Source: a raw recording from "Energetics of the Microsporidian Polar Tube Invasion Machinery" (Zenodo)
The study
The authors film live spores of the microsporidian Anncaliia algerae in a polar tube firing (germination) assay. The medium contains 0, 0.5, 1, 2, 3 or 4% methylcellulose, a thickener that raises viscosity; 0% is the control.

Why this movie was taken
It is one of many single-spore clips in the viscosity series, spore 4 at 0.5%. There is one greyscale transmitted-light channel (exact contrast method uncertain) and no fluorescent marker; brightness reflects refraction and focus. The single panel is 54.1 by 55.8 µm at 0.1524 µm per pixel, with 191 frames 7.59 ms apart (about 132 per second), 0 to 1.44 s. Time 0 is only the clip start; the germination trigger, its timing and the temperature are unknown. The authors cropped the clip in space and time around one spore, and other spores and tubes may be in view. All frames were kept, with light smoothing and a fixed contrast curve that boosts faint detail. No projection is described, so out-of-focus parts may be missed. The supplied first and last frames differ in contrast and in the arrangement of objects; the record does not explain this.

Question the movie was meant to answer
What does the spore's polar tube do over time in slightly thickened medium, and how does this compare with other viscosities?

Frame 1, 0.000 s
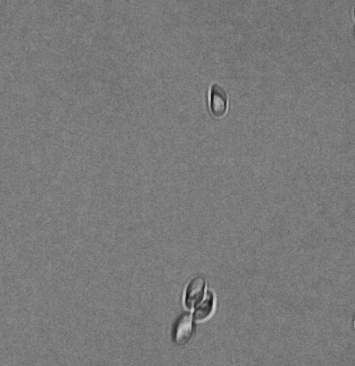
These are spores of *Anncaliia algerae*, dormant parasite cells that infect by firing a polar tube. From other work, each spore has a stiff chitin and protein wall, and the tube lies coiled inside, anchored at the anterior end by a disc, with a nucleus-bearing sporoplasm and a posterior vacuole behind. Germination is thought to raise internal pressure, probably by osmotic water entry. The tube then bursts through the thin apical wall, everting like a turned-out sleeve so that new tube emerges at its tip. Infectious cargo travels through it, normally into a host cell. Methylcellulose tests how far outside drag limits tube speed and length, and so where the spore's energy is spent; at 0.5% the added resistance should be modest.

At clip start no tube is visible from any spore. The isolated spore, about 5 by 3 µm, is still refractile and sharply outlined, consistent with a loaded, unfired cell. The pale region filling its rounded end is probably the posterior vacuole, which would make the tapered end the firing pole, though refraction alone cannot prove either. Three more spores touch one another in a cluster, and their differing internal contrast could reflect tilt, focus or physiological state. Whether germination has already been triggered inside any of them cannot be seen.

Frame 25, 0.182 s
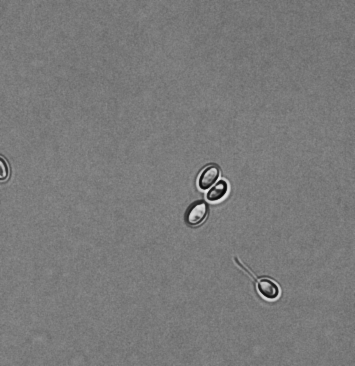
A spore that was outside the field at clip start has now germinated and is everting its polar tube. The isolated spore meanwhile leaves the field unfired. The tube is first faintly visible at about 0.10 s and clear by 0.12 s, as a short stub at the pole facing the cluster. It reaches roughly 3 µm by 0.15 s and nearly 5 µm by 0.18 s, so it advances at about 55 µm/s with no obvious pause. The apical wall has therefore been breached, and pressure inside is probably driving new tube out at the tip.

The tube is nearly straight, so thickened medium is not visibly buckling it. The spore body stays refractile and keeps its outline, fitting a rigid wall and most contents still inside; no cargo can be distinguished in the tube.

All the spores shift together, fast at first and then more slowly, and sharpen. That suggests stage and focus adjustment or a settling flow rather than recoil. The three clustered spores show no tube.

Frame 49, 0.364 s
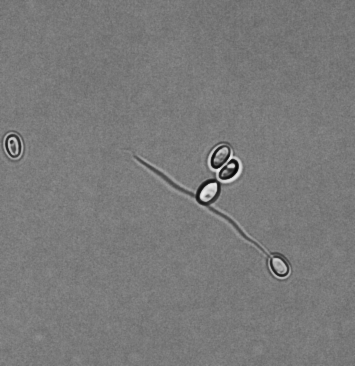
The spore is accelerating its tube: it has grown from about 5 to 27 µm in 0.18 s, with tip speed rising from roughly 50 to 180 µm/s, so the opening pace was only a slow start. Drag from the medium does not stop this acceleration, although that alone cannot show that drag is unimportant. The driving pressure may still be building, or resistance inside may be falling as the coil unpacks; the movie cannot separate these.

The shaft develops shallow bends that flatten but stay at about the same distance from the spore while the tip races on. That fits eversion, which adds tube at the tip, rather than a finished tube sliding out.

The tip meets the nearest clustered spore at about 0.27 s and emerges beyond it at about 0.30 s without an obvious stall. That spore is not displaced relative to its neighbours, so the tube probably passed over or under it.

The firing spore's interior becomes paler and more uniform, perhaps as coiled tube and contents leave, although focus may contribute. No cargo is identifiable, and no other spore has fired.

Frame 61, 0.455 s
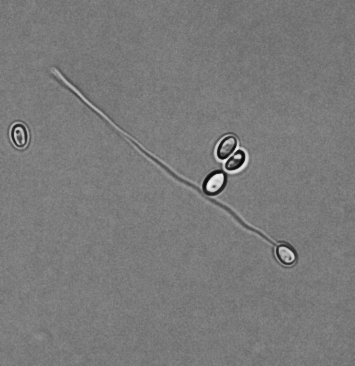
The spore has passed its fastest phase of eversion and is now slowing. Measured from the spore to exclude the shared drift, the tube grows from about 27 to 44 µm: the tip runs at roughly 250 µm/s until about 0.41 s, falls to about 140 µm/s, then to about 50 µm/s in the last 15 ms. The peak is near the 300 µm/s reported for this species (PMC10468886). Driving pressure may be dropping, the unfired tube may be running out, or friction may be rising as the tube lengthens; one spore cannot separate these. The distal tube turns brighter and its end broader, probably from tilting out of focus, which could hide some length; arriving cargo is possible but unproven.

The proximal bends persist while the tip advances, again fitting growth at the tip. Dark patches appear inside the firing spore, perhaps remaining contents rearranging, while its wall keeps its shape. No other spore fires.

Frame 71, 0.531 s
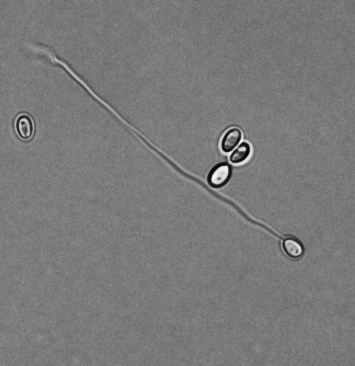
The spore is still everting its tube, but slowly, and the newest part has left the straight course. Measured from the spore, the tube lengthens from about 44 to 49 µm, an average near 65 to 75 µm/s with no clear stop. So the sharp slowdown in the last note settles into a low-speed tail rather than ending growth. The blurred, fading tip makes this a minimum length.

From about 0.49 s the new tube turns aside, leaving a kink about 44 µm from the spore, near where the tip had been at 0.455 s. The shaft behind keeps its course, so the bend probably formed at the eversion front. A chance obstacle need not be invoked: extruded tubes of this species often end in a J-shaped hook (PMC10468886), and the terminal stretch has its own protein make-up, carrying PTP4 and lacking PTP3 (PMC10229552). An intrinsically curved or softer end is therefore possible, as is a weakly driven tip deflected by drag.

The spore keeps its outline and dark internal patches, so contents may remain inside. No cargo emerges visibly, and the neighbouring spores remain unfired.

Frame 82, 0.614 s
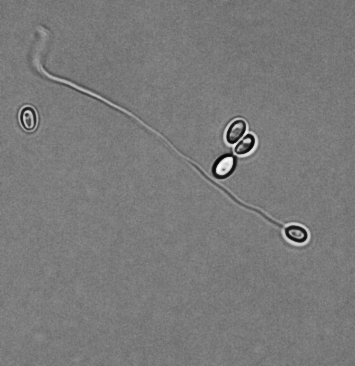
The main extension of the tube is over, and the firing spore and its tube are now changing posture. Measured from the spore, the tube reaches about 51 µm, only 1 to 2 µm more than before. That is near 20 µm/s at most, and the blurred tip hides whether growth continues more slowly still.

The kink stays about 44 to 45 µm from the spore, but the last few micrometres swing one way as the shaft behind swings the other, so the shaft no longer holds its course. After allowing for shared drift, the kink moves over 3 µm, and the spore turns and shifts slightly. Late tip growth pushing back, elastic relaxation or local flow could cause this. The tube's crossing with the cluster stays near the middle of the movement, without the clustered spores being pushed.

The spore's outline thickens and its pale interior narrows while the clustered spores look unchanged, so it has probably tilted or changed height, though emptying may contribute. No emerging cargo is identifiable.

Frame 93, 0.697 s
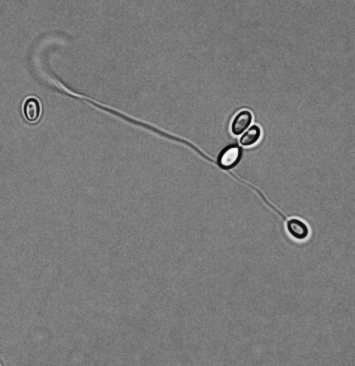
The tube is now growing very little, and it mainly changes shape. The path traces to about 52 to 53 µm, against 51 µm before, but the blurred end makes that small gain uncertain. Over the first 40 ms or so the sharp kink opens into a smooth hook, and the end tilts out of focus. A J-shaped end is known from extruded tubes of this species (PMC10468886), so the curl may be partly built in; late tip growth under drag, elastic bending or local flow could also shape it.

Allowing for shared drift, the distal shaft swings about 3 µm one way while the tube near the cluster shifts the other way and the spore turns further. The tube moves across the end of the nearest clustered spore without displacing it, so it probably lies above or below.

The shaft darkens beyond the cluster and the firing spore's pale interior narrows; tilt or height change could explain both, though cargo leaving remains possible. No sporoplasm is visible at the tip, and no neighbour fires.

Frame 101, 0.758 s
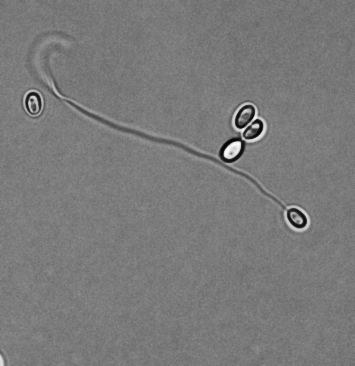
The tube has entered a near-static phase in which any lengthening is too slow to resolve. Its path traces to about 52 to 53 µm, and a gain of a few tenths of a micrometre over 60 ms is within the error of the blurred end. In other work, sporoplasm transport starts when the tube is about half out and takes place mainly during this stage (PMC10381864), so cargo may be moving inside although nothing here marks it. Driving pressure may be falling or balanced by resistance, or most of the coil may be used up.

After allowing for shared drift, the shaft beyond the cluster swings nearly 3 µm sideways toward the isolated spore and its step-like bend flattens. The firing spore shifts a little under 1 µm toward the cluster, while the distal hook keeps its curve. Elastic recovery or local flow could explain this. The tube slides clear of the clustered spore's end without dragging it, so it is probably not stuck there.

The proximal shaft gradually darkens and looks broader. Cargo could be filling it, but a focus change is at least as likely. No sporoplasm emerges, and no neighbour fires.

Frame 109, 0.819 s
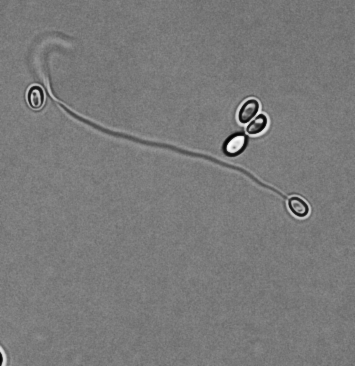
The tube remains near its full length, about 53 µm, with any growth over these 60 ms still too small to resolve, so cargo may be in transit while the shaft changes posture. The out-of-focus hook keeps its curve, and the movement seen is mostly rotation and straightening.

After allowing for shared drift, the firing spore shifts almost 1 µm toward the cluster's side while the shaft moves the opposite way, by 1 to 2 µm, most strongly near the hook. The tube opens a clear gap beside the clustered spore and comes close to the isolated one, displacing neither, so there is still no sign that it adheres. Stored bending in the tube wall, damped by the medium, could drive this; local flow could too.

The firing spore's outline gradually thins and its interior widens and turns greyer, reversing the narrowing noted earlier. That reversal favours tilt or height change, because the neighbours look unchanged, but emptying may contribute. No sporoplasm is identifiable at the tip, and no neighbour fires.

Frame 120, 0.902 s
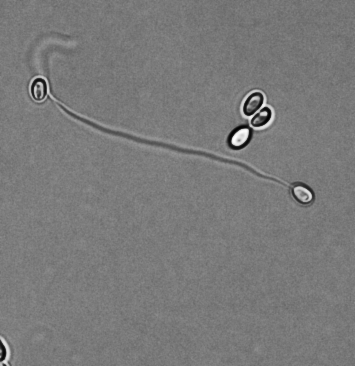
The spore is still slowly extending the far end of its tube. The shaft and the limb of the hook stay constant in length, but the stretch beyond the hook's bend grows by about 0.8 to 1 µm in 83 ms, roughly 10 µm/s, taking the path to about 54 µm. The new piece runs on straight from the curl while the curl stays in place, and its focus does not change, which fits eversion at the tip better than an uncurling hook.

The firing spore moves steadily by another 0.7 to 0.9 µm relative to the other spores, toward the cluster's side, and the proximal bend is flattening. Elastic recovery of the tube wall would do this, as would local flow.

The hook's base and the middle shaft hardly move in the field while the unfired spores drift together by over 1 µm. The distal tube may be held elsewhere or lie in a differently moving layer. It now meets the isolated spore's edge in projection without clearly displacing it.

The firing spore's interior brightens and its rim turns diffuse while its neighbours look unchanged. Tilt or a height change probably explains this better than emptying. No sporoplasm is identifiable, and no neighbour fires.

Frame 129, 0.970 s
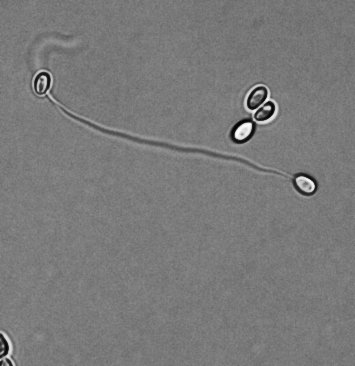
The spore goes on adding tube slowly at the far end while it swings on an almost stationary shaft. The stretch beyond the hook's bend lengthens by about 0.5 µm in 68 ms, taking the path to nearly 55 µm. Its newest part begins to turn the other way, leaving a shallow trough behind it. Bends left in place while the end moves on are what growth at the tip should produce.

The middle shaft and the hook's base barely move in the field while the unfired spores drift together by about 1 µm. The tube may be held out of focus or lie in slower-moving fluid. The fired spore moves about 1.5 µm, roughly 0.5 µm more than its neighbours, and carries the first stretch of tube with it. The proximal tube therefore acts as a flexible tether, though elastic recovery and flow remain inseparable.

The isolated spore keeps pace with the cluster but rotates slightly as its lower end passes the tube. Light contact could do this, but so could a local flow.

The fired spore's rim darkens again without a change in body size, favouring focus or tilt over emptying. No sporoplasm is identifiable, and no neighbour fires.

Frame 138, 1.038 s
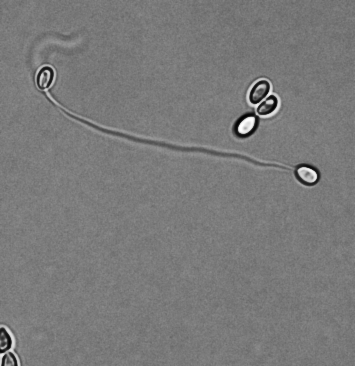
The spore continues its slow terminal eversion. The end beyond the hook's bend gains about 0.4 µm in 68 ms, near 6 µm/s, and bends away from its former line, while the trough behind it stays where it formed. The total path is now about 55 µm. This creeping growth probably accompanies cargo transport, which nothing here marks directly.

The fired spore moves about 1.5 µm, again roughly 0.5 µm more than the unfired spores, at a steady pace rather than in jerks. Its first stretch of tube swings with it and lies flatter against the shaft, while the mid-shaft and the hook's base barely move. Bending is thus concentrated near the spore, fitting a flexible tube whose far part is held or sits in slower fluid. Elastic recovery and flow remain inseparable.

The isolated spore keeps up with the drifting cluster and rotates a few degrees further, with the tube now meeting its lower pole in projection. Continued rotation keeps light contact possible, but its unhindered drift argues against firm attachment.

The fired spore keeps its size, pale interior and central dark patch, so the frames do not show how much content remains inside. No sporoplasm is identifiable, and no neighbour fires.

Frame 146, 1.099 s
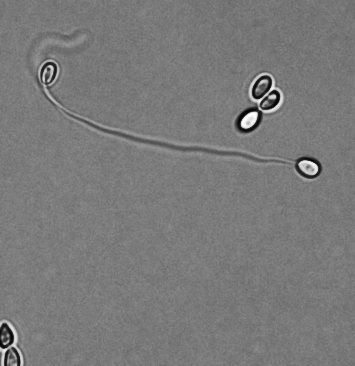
The spore is still everting the end of its tube slowly. The far end advances by roughly 0.5 µm in 61 ms, to a path of about 55 to 56 µm, while the hook's base and the trough behind the tip stay put. The movement is along the tube's own line and leaves earlier bends unchanged, so it is better read as growth at the tip than as a free end drifting with the spores.

The spore moves about 1.1 µm while the unfired spores drift 0.8 to 0.9 µm, so its own swing is only about 0.3 µm, slightly less than in the last interval. It turns a few degrees and its first stretch of tube flattens further, while the mid-shaft barely moves. This fits a flexible tube losing its last proximal bend, though a slackening local flow would look similar.

The isolated spore slides along the tube in projection without clear further rotation, weakening the case for contact. The fired spore keeps its size, pale interior and dark patch; no sporoplasm is identifiable, and no neighbour fires.

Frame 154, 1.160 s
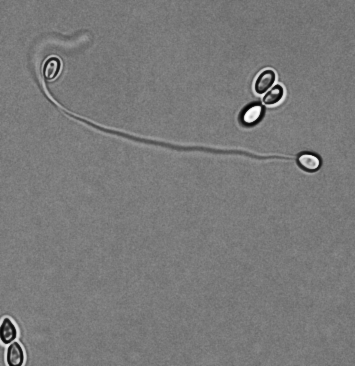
The far end of the tube creeps on, gaining only about 0.3 µm in 61 ms, and the fired spore's independent swing has nearly died away. The total path is close to 56 µm, and the bends behind the tip remain where they formed.

The spore moves about 0.9 µm, much like the unfired spores, whereas it had been outrunning them. It keeps pace with their drift across the tube but lags by roughly 0.3 to 0.4 µm along the tube's axis. That is what a flexible but nearly inextensible tether would do: it bends readily but resists being pulled lengthwise. A different local flow could give the same pattern. The first stretch of tube tilts with the spore, while the mid-shaft and base of the hook stay almost still.

The isolated spore's lower pole slides clear of the tube without dragging it, further weakening the case for adhesion.

The fired spore keeps its size and central dark patch, so its emptying remains unresolved. No sporoplasm is identifiable, and no neighbour fires.

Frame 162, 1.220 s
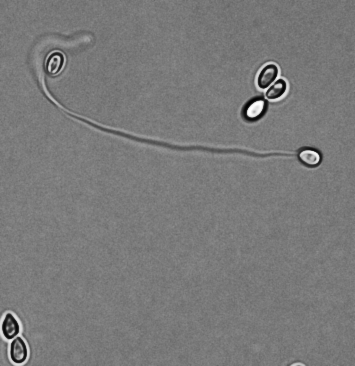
The spore keeps extending the tube's end slowly while the tube tethers it against the drift. The stretch beyond the hook's bend gains roughly 0.5 µm over 60 ms, and the newest part arches over into a second bend, while the trough behind it keeps its place. The total path is about 56 µm.

Over the same time the unfired spores move about 0.8 to 0.9 µm. The fired spore nearly matches them across the tube (about 0.75 µm) but again lags by 0.3 to 0.4 µm along its axis. Repeating this pattern strengthens the case for a tube that bends easily but resists stretching, although slower local flow is not excluded. The first stretch of tube shifts with the spore and fades into a nearly still mid-shaft and hook base, so the bending remains close to the spore.

The isolated spore moves on into the hook's curve without pulling the tube, again arguing against adhesion.

The tube's blurred end looks slightly rounder, which the new bend or a focus change could explain; no sporoplasm can be identified. The fired spore keeps its outline and internal patches, and no neighbour fires.

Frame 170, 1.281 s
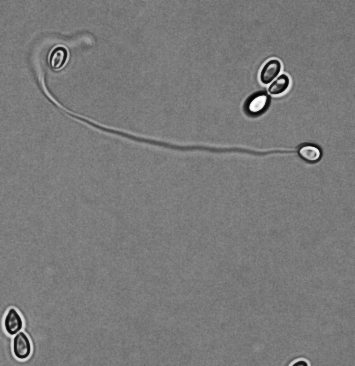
The tube's terminal growth is now close to the limit of what can be resolved, about 0.1 to 0.3 µm in 60 ms, at a path of 56 to 57 µm. Its newest part turns down from the second bend. The tube still tethers the fired spore against the drift. The unfired spores move steadily by 0.8 to 0.95 µm, while the fired spore moves about 0.6 µm, almost entirely across the tube. It lags by 0.4 to 0.5 µm along the axis, where it barely advances at all, further supporting a wall that bends easily but resists stretching. The spore itself hardly turns, and only the first stretch of tube shifts with it, coming to lie almost in line with the shaft.

Because the mid-shaft and the hook's base stay still in the field, the present drift is not a simple stage shift. It is more likely flow past a tube held somewhere, perhaps on a surface out of focus.

The isolated spore moves farther from the shaft without pulling it. The blurred end does not swell further, so the slight rounding noted before gives no support for emerging sporoplasm. No neighbour fires.

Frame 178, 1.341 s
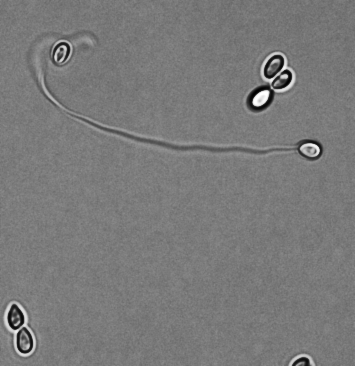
The tube's far end is bending over and adding at most 0.3 µm of path, while the fired spore, still tethered, falls further behind the passive drift. The total path is now about 56 to 57 µm.

The unfired spores move another 0.8 to 1 µm in 60 ms. The fired spore moves only about 0.5 µm, almost all of it across the tube, and makes essentially no advance along the tube's axis. Its sideways travel has dropped from about 0.75 to 0.6 to 0.5 µm over successive intervals. Over the same time its first stretch of tube has come nearly into line with the still shaft, so less slack and less stored bend remain. Elastic straightening, a tether near its limit and slower local flow would all fit.

The isolated spore reaches the hook's far side in projection without displacing it. The tube's end curves round and partly fades rather than swelling, so there is still no evidence of emerging sporoplasm. The fired spore keeps its outline and internal patch, and no neighbour fires.

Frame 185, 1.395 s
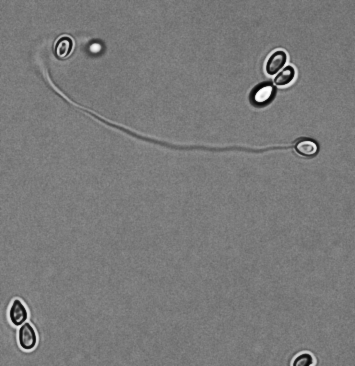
The fired spore has probably now released its sporoplasm. A small bright point forms at the tube's tip at 1.357 s, and by 1.364 s a compact round body sits there, about 2.8 µm across with its dark rim. By 1.395 s it has grown to about 3.3 µm, with a brighter core near 1.4 µm wide. Its sudden appearance at the tip, rather than drifting in, strongly favours emergence; without a nuclear or membrane marker its identity is inferred. It comes roughly 0.9 s after fast extension ended, with slow terminal growth in between, as though the tip opens late or cargo needs time to arrive.

As the body appears, the distal shaft, previously still, moves inward by 1 to 1.5 µm and the hook fades; within another 15 ms the fired spore starts moving back along the tube's axis, by about 0.4 µm against the drift of its neighbours. The shaft also loses about a quarter of its contrast, perhaps as refractile contents leave it. The tube may be shortening, as reported after sporoplasm release (PMC10468886, PMC10931468), but bending out of focus prevents a length measurement. The fired spore's wall keeps its shape, consistent with a rigid shell left behind.

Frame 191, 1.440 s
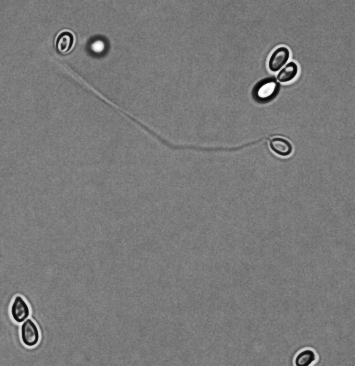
The fired spore is now being drawn along its own tube, strengthening the case that the tube shortens after releasing its sporoplasm. The spore moves about 4 µm toward the tube's far end, against the drift of its unfired neighbours. It starts slowly, peaks near 130 µm/s around 1.41 to 1.42 s, then slows but does not stop.

A bend in mid-shaft stays put, and the traceable stretch between it and the spore shortens by roughly 3 µm. Beyond it, the curved shaft fades and reappears almost straight within about 15 ms, losing its hook as a taut tube would. The shaft is now about half as contrasted as before release, fitting an emptier or thinner tube, though focus may contribute. The wall probably recoils as cargo and pressure leave; total length, and how far it has shortened, remain uncertain.

Near the end the spore turns and its first stretch of tube bends again, so tension is not uniform. The spore's interior greys, from emptying or from tilt. The presumed sporoplasm stays round and widens from about 3.3 to 3.9 µm with its rim, as if still filling or rounding up, though its height may also be changing. Its connection to the tube is not visible. No neighbour fires.

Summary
An *Anncaliia algerae* spore infects by everting a coiled tube, probably driven by internal pressure, and passing its sporoplasm through it. One spore fires here. Its tube emerges by about 0.12 s and speeds up from roughly 50 to 250 µm/s by 0.41 s. It then slows sharply, reaching about 44 µm at 0.455 s and 52 to 53 µm by about 0.70 s. Proximal bends stay near the same distance from the spore while the tip advances, which fits growth at the tip.

From about 0.75 to 1.34 s the tube's hooked end still creeps forward by about 4 µm, near 7 µm/s, laying down new bends that stay in place. Meanwhile the shaft swings, straightens and then tethers the spore as unfired neighbours drift past. A compact body, probably the sporoplasm, appears at the tip at 1.357 to 1.364 s and widens to nearly 4 µm with its rim. The tube pales, the spore moves about 4 µm along it against the drift, and the hook is lost by 1.440 s, probably as the emptied tube recoils. The spore wall keeps its shape throughout, and no neighbour fires.

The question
The movie answers the first half fairly clearly. At 0.5% methylcellulose the tube everts about 44 µm in roughly 0.35 s (0.12 to 0.455 s), accelerating before it slows. It adds a slow terminal stretch, to 56 or 57 µm by 1.34 s, releases the presumed cargo (1.357 to 1.364 s) and afterwards probably shortens (to 1.440 s). Reviews describe the same order of elongation, near-static phase, cargo exit and shortening (PMC10381864, PMC10931468). Blur at the far end makes absolute length uncertain by a micrometre or two, and the amount of shortening unknown.

This movie alone cannot compare viscosities. One 0% and one 4% clip of the series show the same profile, an accelerating tip that peaks at roughly 340 and 270 µm/s and then a curled, slow distal end. So thickening does not grossly change the course, but single spores cannot test smaller effects or show whether drag, driving pressure or exhaustion of the coil ends growth. Matched sets at 0 to 4% are needed.

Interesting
1. Cargo appears about 0.9 s after fast extension ends, while the tube's end is still creeping forward. Slow transit or a late opening of the tip could explain the wait; both have been proposed (PMC10381864). I am confident of the delay and fairly confident of the body's identity, because a similar body appears at the tip in 0% and other 0.5% spores. The shaft's darkening (0.70 to 0.90 s) might be cargo filling or focus. Nuclear and membrane dyes, filmed at this speed, would test both.

2. The spore is drawn along its tube after the body appears. The wall may store elastic strain that cargo or pressure holds until release. The motion is clear; true shortening is probable and has been reported (PMC10468886). Three-dimensional tracking of tube length and diameter, comparing tubes that do and do not release cargo, would test this.

3. The tube turns aside near 44 µm, just as eversion slows, and everything beyond is curled. A J-shaped end is known in this species (PMC10468886), and the terminal stretch has its own proteins, with PTP4 present and PTP3 absent (PMC10229552). A built-in curve or softer wall may therefore shape it, or a weakly pushed tip may simply deflect easily. My confidence between these is low. Labelling PTP3 and PTP4 in tubes filmed while firing, and mapping kink position against tip speed, would distinguish them.

